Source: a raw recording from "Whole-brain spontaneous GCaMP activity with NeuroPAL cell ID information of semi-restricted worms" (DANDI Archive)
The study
The authors image nearly all head neurons of young adult C. elegans in 3D, with no stimulus, to record how spontaneous activity is distributed over identified neurons. Cells are tracked using the red marker and identified from NeuroPAL colours in a separate image, not shown here.

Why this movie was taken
It is one recording of a collection from different worms, not chosen for any event, so it may be uneventful. Worm 2308918_03 (NeuroPAL strain KDK92) is semi-restricted in a microfluidic device, so it can still move somewhat. Left panel: GCaMP in neuronal nuclei, brighter when calcium rises. Right panel: the same field in the red channel, TagRFP-T, a calcium-insensitive reference for nuclear position and movement. Spinning-disk confocal; each frame is a maximum projection of 25 planes 1.5 µm apart, so nuclei at different depths can overlap. 200 frames over 119.2 s (about 0.6 s apart), an excerpt (raw frames 1088-1287 of 1646). Pixels 0.32 µm. Contrast is fixed but set separately for each panel; motion and bleaching are not corrected. The view may be rotated or mirrored.

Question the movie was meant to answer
Without a stimulus, does GCaMP brightness change in any head neurons, where and when, and can such changes be told apart from movement using the red channel?

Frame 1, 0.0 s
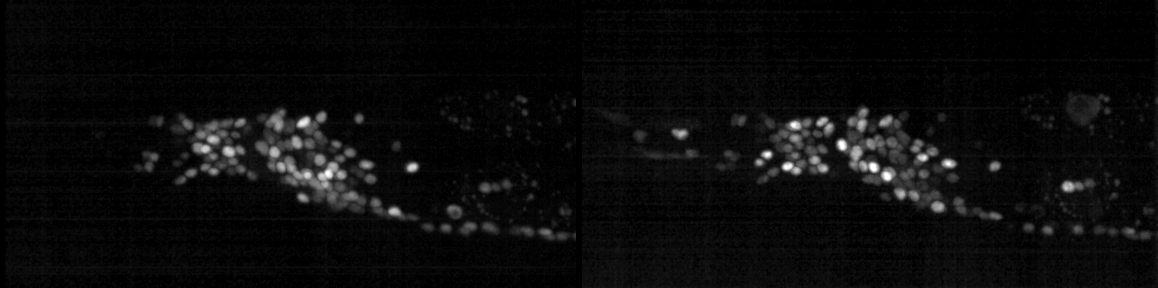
The brain of a young adult *C. elegans* is laid out here as its nuclei. The anterior ganglion lies toward the nose. Behind it, a narrow gap almost free of nuclei probably marks the nerve ring, the neuropil where these cells make most of their synapses. The lateral, dorsal and ventral ganglia crowd behind the gap and taper through the probable retrovesicular ganglion into a single file of ventral cord motor neurons, which marks the ventral side. The speckles farther back, present in both channels, are probably autofluorescent gut granules.

Most worm neurons signal with graded potentials. Depolarisation opens voltage-gated calcium channels, and nuclear GCaMP reports the resulting calcium rise, slowed and smoothed. In other whole-brain recordings, groups of command and motor neurons switch together between forward and reverse states without any stimulus. This recording asks whether such spontaneous changes appear here.

At this moment GCaMP is uneven: a few nuclei in the ventral part of the posterior cluster, one dorsal nucleus and one at the start of the cord outshine dim neighbours. Those cells may hold high calcium, but expression and overlap in depth also set brightness, and TagRFP-T is uneven too. One frame therefore gives a baseline, and only changes in GCaMP without matching TagRFP-T changes will indicate activity.

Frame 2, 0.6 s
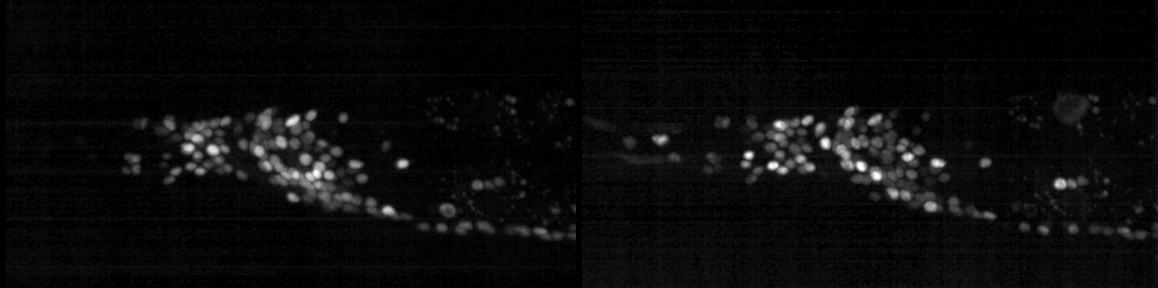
The worm's head is moving forward, and its brain is stretching slightly along the body axis. In both GCaMP and TagRFP-T, anterior ganglion nuclei advance about 5 µm, most nuclei behind the ring nearer 3.5–4 µm and the cord little more than 1 µm, so the tissue lengthens gradually from cord to nose and the probable nerve ring gap widens by 1 µm at most. A head this soft probably lengthens as body-wall muscles shift their balance of contraction, perhaps with a pull from the pharynx, although the movie shows no muscle directly.

The neurons show no convincing calcium change. The bright dorsal nucleus and the bright ventral group keep their rank among their neighbours. Two adjacent anterior nuclei now overlap into one brighter spot, while a nucleus at the rear edge of the gap pulls clear of its neighbour; both changes are explained by the cells moving past each other. The stability over 0.6 s is expected of graded, slow signals, and suggests the baseline pattern was not a brief flash.

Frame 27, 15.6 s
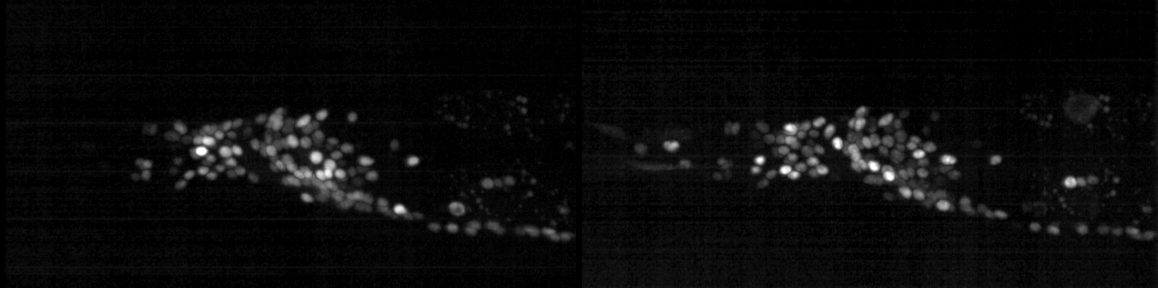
One anterior ganglion neuron now shows a convincing spontaneous calcium rise. Its GCaMP is unremarkable through about 9 s, climbs from about 10 s, and by 13.2 s makes it the brightest nucleus in the head, still so at 15.6 s. TagRFP-T shows no matching flare, so neither movement nor focus explains it. A sustained rise over seconds suggests prolonged depolarisation admitting calcium.

It is not alone. A neuron nearer the rear of the same ganglion starts bright, loses about 70% of its GCaMP by 9.6 s and regains most of that by 15 s. Behind the probable nerve ring, the large nucleus just dorsal and anterior to the bright ventral group brightens about 1.5-fold between 11 and 15.6 s. TagRFP-T barely changes in either.

The head extends about 7 µm until roughly 5 s, retracts about 13 µm at its front by 10.8 s, then partly re-extends. Both anterior rises begin around the end of that retraction and outlast it; the cells could help drive the movement, sense it, or merely coincide. They remain unidentified.

The bright dorsal nucleus and the nucleus at the rear edge of the ring gap each lose about a quarter to a third of their GCaMP without equal TagRFP-T loss, so their calcium is probably falling.

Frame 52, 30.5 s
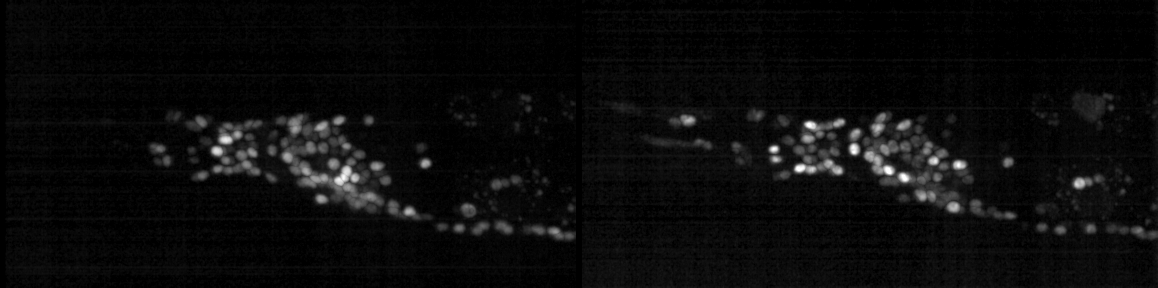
The anterior neuron's calcium rise was a transient. Its GCaMP is no longer the brightest in the head by about 20 s and drifts down toward that of its dorsal neighbour by 30 s, probably as channels close and pumps clear calcium, with the indicator slowing the apparent decay. The neuron nearer the rear of the same ganglion also falls, to a third of its peak by 23 s.

Behind the probable nerve ring, neighbouring neurons diverge. The large nucleus just dorsal and anterior to the ventral group peaks at about 17 s and roughly halves by 29 s, while one or two overlapping nuclei just ventral and posterior to it brighten by 20.4 s and remain the brightest spot. A pair in the middle of the posterior cluster also fades. TagRFP-T shows no matching pattern, and opposite changes in adjacent cells argue against bleaching alone. These neurons might belong to opposing circuit states, but without identities that is a guess.

The foremost nuclei stay extended until about 23 s, retract about 16 µm by 25.2 s, re-extend about 13 µm, then retract about 12 µm. The posterior cells' slow GCaMP shifts do not follow this back-and-forth, and the rear anterior neuron does not brighten with the 25 s retraction, so movement alone does not explain them.

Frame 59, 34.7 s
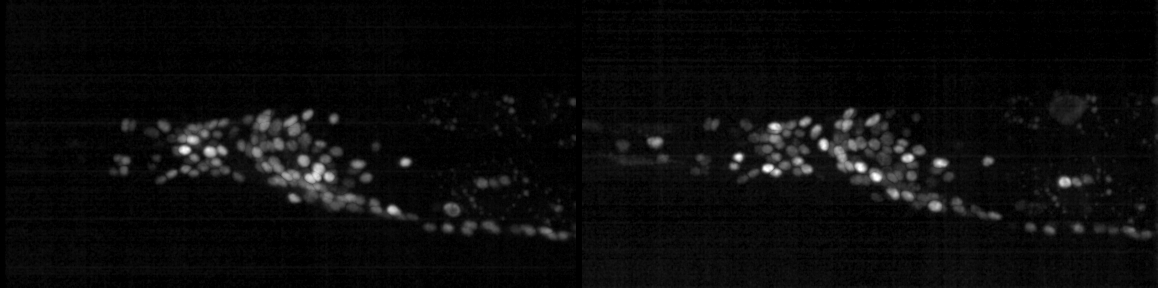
One neuron near the rear of the anterior ganglion raises its calcium sharply as the head finishes pulling back and pushes out again. Its GCaMP climbs almost threefold between 30.5 and 34.7 s while TagRFP-T barely changes, repeating the rise it made just after the retraction near 11 s. It could be driven with the head muscles or sense their stretch, both guesses. The neuron farther forward that had the first transient also brightens again, by up to about 40%, but its TagRFP-T fluctuates too.

Most other head neurons hold their calcium state. The bright ventral group behind the probable nerve ring stays prominent throughout, although the head retracts about 6–9 µm until 31.7 s and then extends roughly 16–21 µm. These cells have stayed bright for about 14 s through several reversals, which favours sustained depolarisation over a movement artefact. The nucleus just dorsal and anterior to them recovers modestly after its decline.

Over the whole interval the cord moves only 3–4 µm while the head ganglia advance about 10 µm, so the tissue between them lengthens and the ventral ganglion draws out obliquely. Relaxing body-wall muscle probably allows this. No broad calcium switch accompanies the extension.

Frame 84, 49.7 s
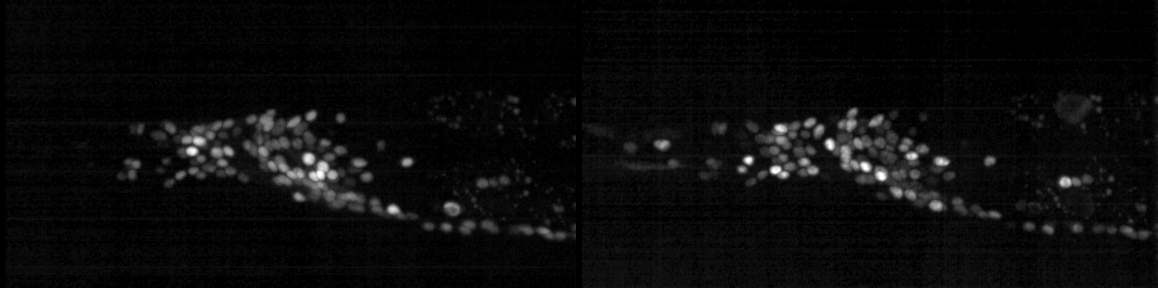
The neuron just dorsal and anterior to the bright ventral group resumes a calcium rise. Its GCaMP holds roughly level until about 42 s, then climbs, and by 49.7 s it rivals the group's brightest members. TagRFP-T shows no comparable gain, so depolarisation is probable. This is the same cell that peaked near 17 s, so it is switching back up. The ventral group itself has stayed bright for almost 30 s, resembling a held state more than a transient; the rising cell may share its input, or may simply follow its own course.

The neuron near the rear of the anterior ganglion that rose at 33–35 s moves the opposite way. It falls to less than a third of its peak by 42 s, while two bright neighbours farther forward remain bright, and starts up again only after about 46 s. That argues against general bleaching and suggests its calcium was cleared.

The foremost nuclei extend about 12 µm until 39.5 s, retract about 22 µm by 47.3 s, then partly re-extend; nuclei behind the probable ring move about 5–7 and 11–14 µm. The ventral group does not follow these reversals, but the anterior neuron is low while the head is extended and rises as it retracts, so that cell may be linked to the movement cycle.

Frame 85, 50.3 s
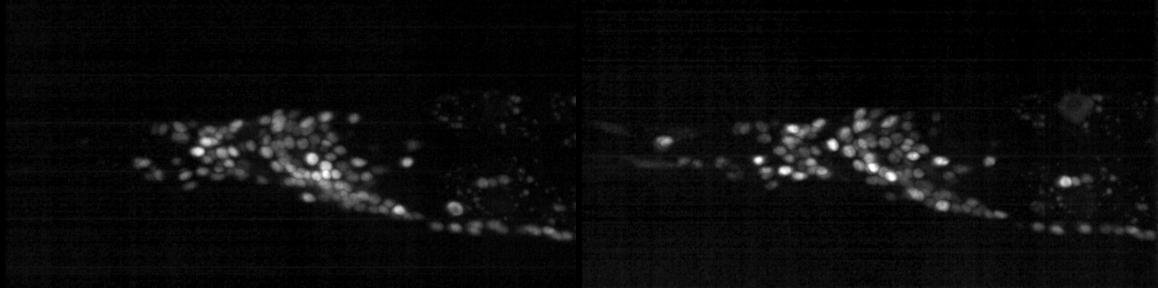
The head is pulling back again, reversing the partial re-extension, while most of its neurons show no convincing calcium change. The dorsal nuclei and one ventral nucleus behind the probable nerve ring move tailward about 2.5–4 µm, and some nuclei at the dorsal and ventral edges of the anterior ganglion move 5–6 µm. Many nuclei nearer the middle of the ganglia move only about 1–2 µm, two at the rear barely move, and the cord shifts about 3 µm. Body-wall muscle contraction probably drives this retraction. The uneven shifts may reflect tissue shear, but planes scanned in sequence through a moving head could exaggerate it.

The recently risen neuron and its ventral neighbours keep their high GCaMP although they slide relative to one another, consistent with a held calcium state. One nucleus at the dorsal rear edge of the anterior ganglion gains about half its GCaMP with hardly any TagRFP-T gain, which may be the start of a calcium rise, but one frame of fast movement cannot settle it. Small brightness differences elsewhere accompany changing overlap, including two dorsal nuclei that now merge, so they are not evidence of activity.

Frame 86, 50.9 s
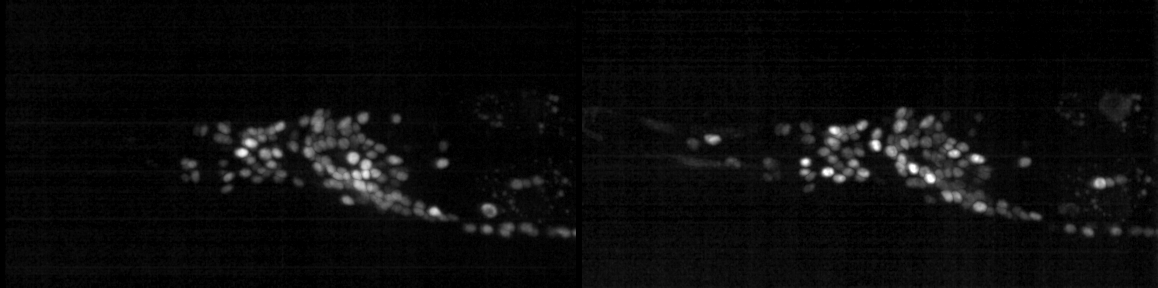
The worm is now sliding backward as a body, not just pulling in its head. The cord motor neurons and gut granules, of which the cord had shifted only about 3 µm in the previous interval, move tailward about 10–12 µm in 0.6 s. Nuclei behind the probable nerve ring move about 11–13 µm and the anterior nuclei about 14–15 µm, so the head also shortens slightly. Body-wall muscle beyond this view is probably pulling the worm back. This could be the start of a reversal or a brief slip within the channel.

Most neurons keep their calcium state: the recently risen neuron and its bright ventral neighbours remain prominent. The nucleus at the dorsal rear edge of the anterior ganglion keeps the GCaMP it gained at 50.3 s and adds a little, now well above its level before the movement, which makes a calcium rise more likely. One nucleus just ventral to the ventral group also brightens clearly in GCaMP, but fast movement during the depth scan or new overlap could explain that one-frame jump. No broad switch accompanies the backward movement, although nuclear GCaMP could lag behind one.

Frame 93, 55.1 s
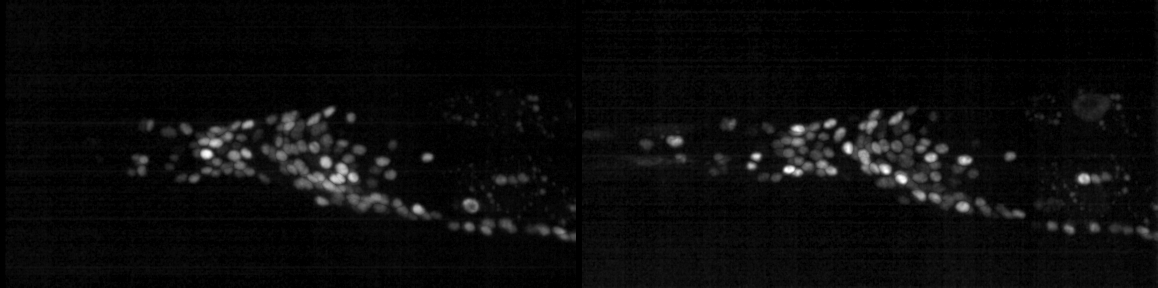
One neuron at the dorsal rear edge of the anterior ganglion now completes a clear calcium rise. Its GCaMP, already raised at 50.9 s, reaches nearly three times its 49 s level by 53.3–53.9 s while TagRFP-T stays steady, then begins to fall. The neuron farther ventral in the rear of the ganglion, which brightened after earlier retractions, also peaks at about 53 s. Both rises outlast the fast movement, so depolarisation is probable; whether the cells drive, sense or merely accompany the pull-back is unknown.

The worm's backward slide stops almost at once. Its brain shifts about 2 µm farther tailward by 51.5 s, then moves steadily forward, so the slide was a brief slip or pull, not the start of a sustained reversal. Relative to 50.9 s, cord and gut granules end up about 5–7 µm forward, most nuclei behind the probable nerve ring about 8–10 µm and the foremost anterior nuclei about 15 µm. So the body advances while the head lengthens, probably as body-wall muscle relaxes unevenly.

Most other neurons keep their calcium states. The recently risen neuron and its ventral neighbours remain bright, if perhaps slightly less so, and the nucleus suspected of brightening at 50.9 s remains unconfirmed as activity.

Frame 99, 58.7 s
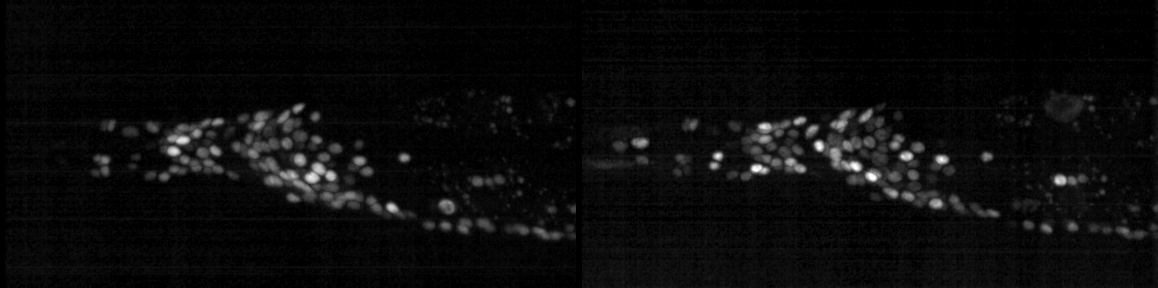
The anterior ganglion quietens as the head stretches: several of its active neurons lose calcium together. The neuron that had led the ganglion drops noticeably between 55.1 and 56.9 s and then stays roughly level with its dorsal neighbour, which holds steady. The nucleus at the dorsal rear edge that peaked at 53.9 s, and the rear neuron that brightens after retractions, each lose about 30% of their 55.1 s GCaMP. TagRFP-T shows no equal loss in these cells, so calcium is probably being cleared after depolarisation ends, although changing overlap could contribute to the first.

The body keeps advancing and the head keeps lengthening. Cord and gut granules move forward about 7–8 µm, the anterior ganglion about 10 µm and the foremost nuclei about 12 µm. Most of this happens by 56.3 s, then the movement slows, as if the muscle-driven stretch were nearing its end.

Behind the probable nerve ring, the ventral group remains prominent throughout, while the recently risen neuron just dorsal to it eases slightly. The group's held pattern still does not follow the movement.

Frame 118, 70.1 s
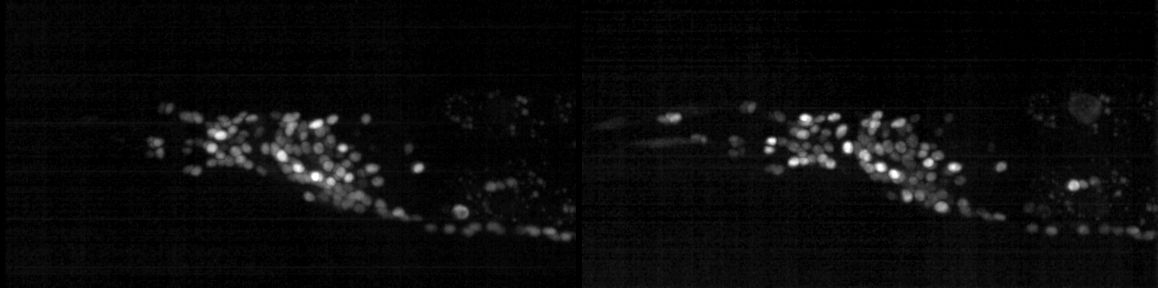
Several neurons behind the probable nerve ring now raise their calcium within seconds of each other, the most coordinated change so far. One nucleus at the rear edge of the ring gap, two more strung ventrally and posteriorly from it, one dorsal nucleus and a small nucleus in the dorsal rear of the cluster begin to climb in GCaMP at about 60–62 s. By 68–70 s they have risen two- to threefold. TagRFP-T shows no comparable gain, so depolarisation is probable. The dorsal, rear-edge and more posterior ventral nuclei were also brighter in the first 10 s and had since faded, so they may be returning to an earlier shared state.

The long-bright ventral group loses its lead, and the neuron just dorsal to it fades near the end, so the held pattern is giving way to another. In the anterior ganglion, the more ventral of the bright pair also dims, unsteadily.

The head retracts about 14 µm by 64.7 s, re-extends about 5 µm, then retracts again. The switch starts during the first retraction but persists through these reversals, so motion alone does not explain it. The cells may share input; in other work, reversal interneurons such as AVA, AIB and RIM are active together when worms reverse [PMC8570696]. Without identities or a clear body reversal, any motor meaning here is a guess.

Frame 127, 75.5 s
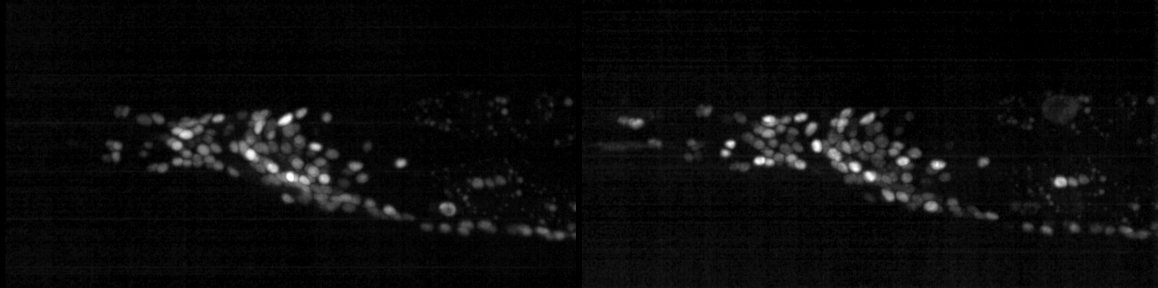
The neurons that rose together before 70 s hold their calcium high, so the new pattern has become a maintained state and not a brief burst. The nucleus at the rear edge of the probable nerve ring gap, the brightest nucleus ventral and posterior to it, and the dorsal nucleus all stay prominent in GCaMP. The nucleus between the first two may be fading slightly. Continued depolarisation probably keeps calcium entry balanced against clearance.

The head barely shifts at first, creeps forward until about 73.7 s, then extends quickly. The foremost nuclei advance about 12 µm overall, those behind the ring about 8–9 µm and the cord only 1–2 µm, so the head lengthens again. No broad calcium change accompanies this faster phase.

The more dorsal of the bright anterior pair dims modestly from about 74 s, and a dorsal nucleus just behind the ring gap brightens slightly from about 73 s. Both changes are small and could partly reflect changing overlap as the tissue stretches.

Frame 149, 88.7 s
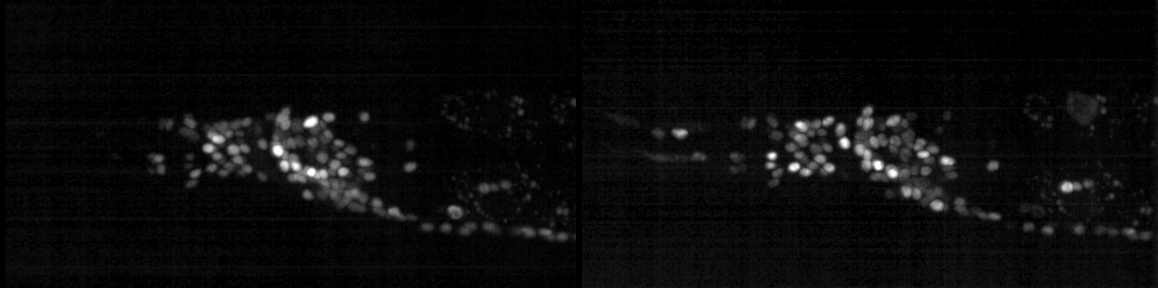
The state established near 70 s strengthens in two of its neurons. The bright dorsal nucleus and the nucleus at the rear edge of the probable nerve ring gap both gain GCaMP by about 78 s, and both stay high through 88.7 s. The more posterior ventral member also stays bright, and the nucleus between it and the gap shows no sustained fade. Probably these cells remain depolarised, with calcium entry matching or exceeding clearance.

The small nucleus in the dorsal rear of the cluster, which had risen with them, does the opposite: it fades steadily to less than half by 88.7 s without a TagRFP-T match, so its calcium is probably falling and it has left the shared state. An isolated nucleus behind the cluster also loses about 40% of its GCaMP while its TagRFP-T stays roughly level.

The foremost nuclei extend about 9 µm until 79.7 s, retract by 84.5 s, re-extend slightly, then pull back roughly 17 µm by 88.7 s. Dorsal gut shifts about 6 µm over the interval but the cord only about 1 µm, suggesting uneven, perhaps dorsally biased, muscle contraction. The maintained calcium outlasts these reversals; extra bright spots in the newly compressed ventral chain may simply be overlap.

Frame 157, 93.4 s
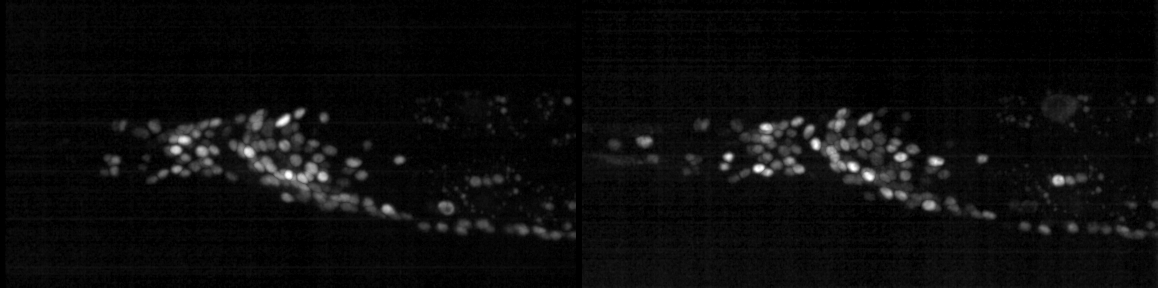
The state held since about 70 s dips: its neurons lose GCaMP together, but by different amounts. The nucleus at the rear edge of the probable nerve ring gap fades by about 15% after 89.3 s and the nucleus strung between it and the posterior ventral member by about 40%. The dorsal nucleus and the more posterior ventral member ease by about 10% at 92–93 s but stay bright. TagRFP-T shows no equally strong loss, so calcium is probably falling, as channels close and clearance gains on entry. Part of the fade in the ventral chain may be lost overlap, because the chain spreads as it stretches.

The anterior ganglion does the opposite. The rear neuron that brightened after earlier retractions rises again, peaking at 91.6–92.2 s at nearly twice its 87–88 s level, about 3 s after the head is fully pulled back; a ventral anterior nucleus also brightens briefly. This repeated timing suggests a link to the movement cycle, although TagRFP-T is too steady for displacement to explain it.

The head finishes its retraction by 89.3 s, then extends, fastest from about 91 to 92.8 s. Foremost nuclei advance about 13–15 µm, those behind the ring 8–10 µm and the cord only 1–2 µm. Dorsal gut returns forward about 7 µm, against roughly 3 µm ventrally, consistent with muscle relaxation after dorsally biased shortening.

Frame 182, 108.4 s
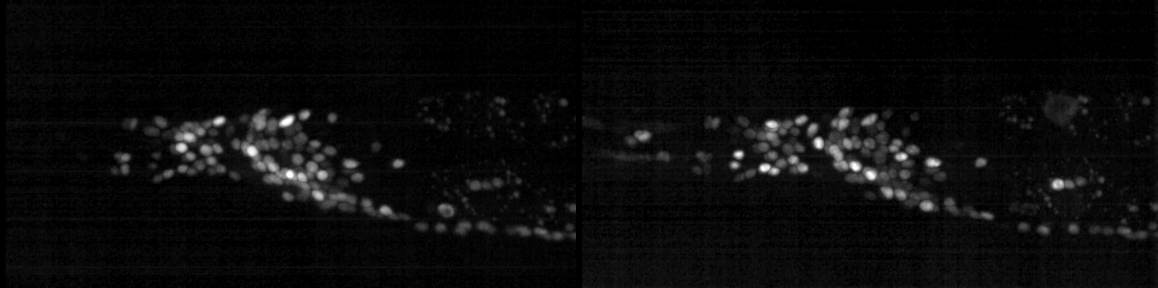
Two neurons fire new, nearly simultaneous calcium rises. One lies at the dorsal rear edge of the anterior ganglion, the same nucleus that peaked near 54 s; its GCaMP stays low until about 106 s, then roughly triples by 108.4 s to make it one of that ganglion's brightest nuclei. The other lies in the posterior part of the ventral ganglion behind the probable nerve ring and about doubles over the same 2.4 s. TagRFP-T shows no comparable gain in either, which favours fresh depolarisation. Both start just after the head's strongest retraction, and the rear anterior neuron that usually follows retractions brightens then too.

The state held since 70 s did not collapse. The nucleus at the gap's rear edge regains strong GCaMP by 95–98 s, stays bright through 103.6 s, then eases slightly, so the fade at 93.4 s was a partial dip. The dorsal nucleus and the more posterior ventral member remain bright throughout, probably still depolarised.

The foremost nuclei advance roughly 10 µm by 100.6 s, retreat about 21 µm by 106.0 s, then re-extend about 8 µm, while the cord moves only 1–3 µm. The head is again lengthening and shortening, probably through body-wall muscle, and the maintained calcium does not follow these reversals.

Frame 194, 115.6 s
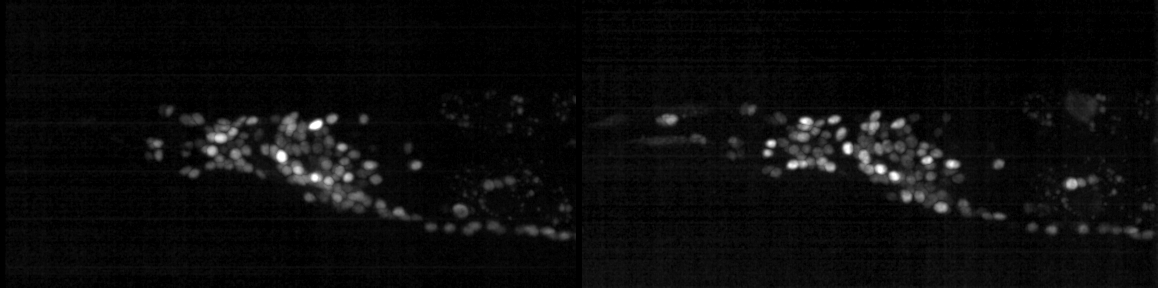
Two transients end while another calcium rise begins. The neuron at the dorsal rear edge of the anterior ganglion peaks at 109.0 s and falls steadily to half by 115.6 s; the nucleus in the posterior ventral ganglion that rose with it peaks at 110.2 s and also halves. TagRFP-T shows no comparable loss in the first and only a modest one in the second, so calcium was probably cleared after brief depolarisations.

Meanwhile the small nucleus in the dorsal rear of the posterior cluster, which had risen at 61 s and faded by 89 s, climbs again: its GCaMP roughly doubles between 111 and 115.6 s against steady TagRFP-T.

The nucleus at the gap's rear edge regains GCaMP by about 109–110 s and stays strong. The dorsal nucleus and the more posterior ventral member remain bright, so parts of this state have now lasted over 40 s.

The head creeps forward until about 112 s, then retracts with increasing speed. The foremost nuclei pull back roughly 15 µm and the dorsal nucleus about 10 µm. From 112 s dorsal gut shifts about 7 µm but the cord only about 2 µm, again suggesting dorsally biased shortening. The rear-edge nucleus brightens before the fastest retraction, so that movement did not cause it.

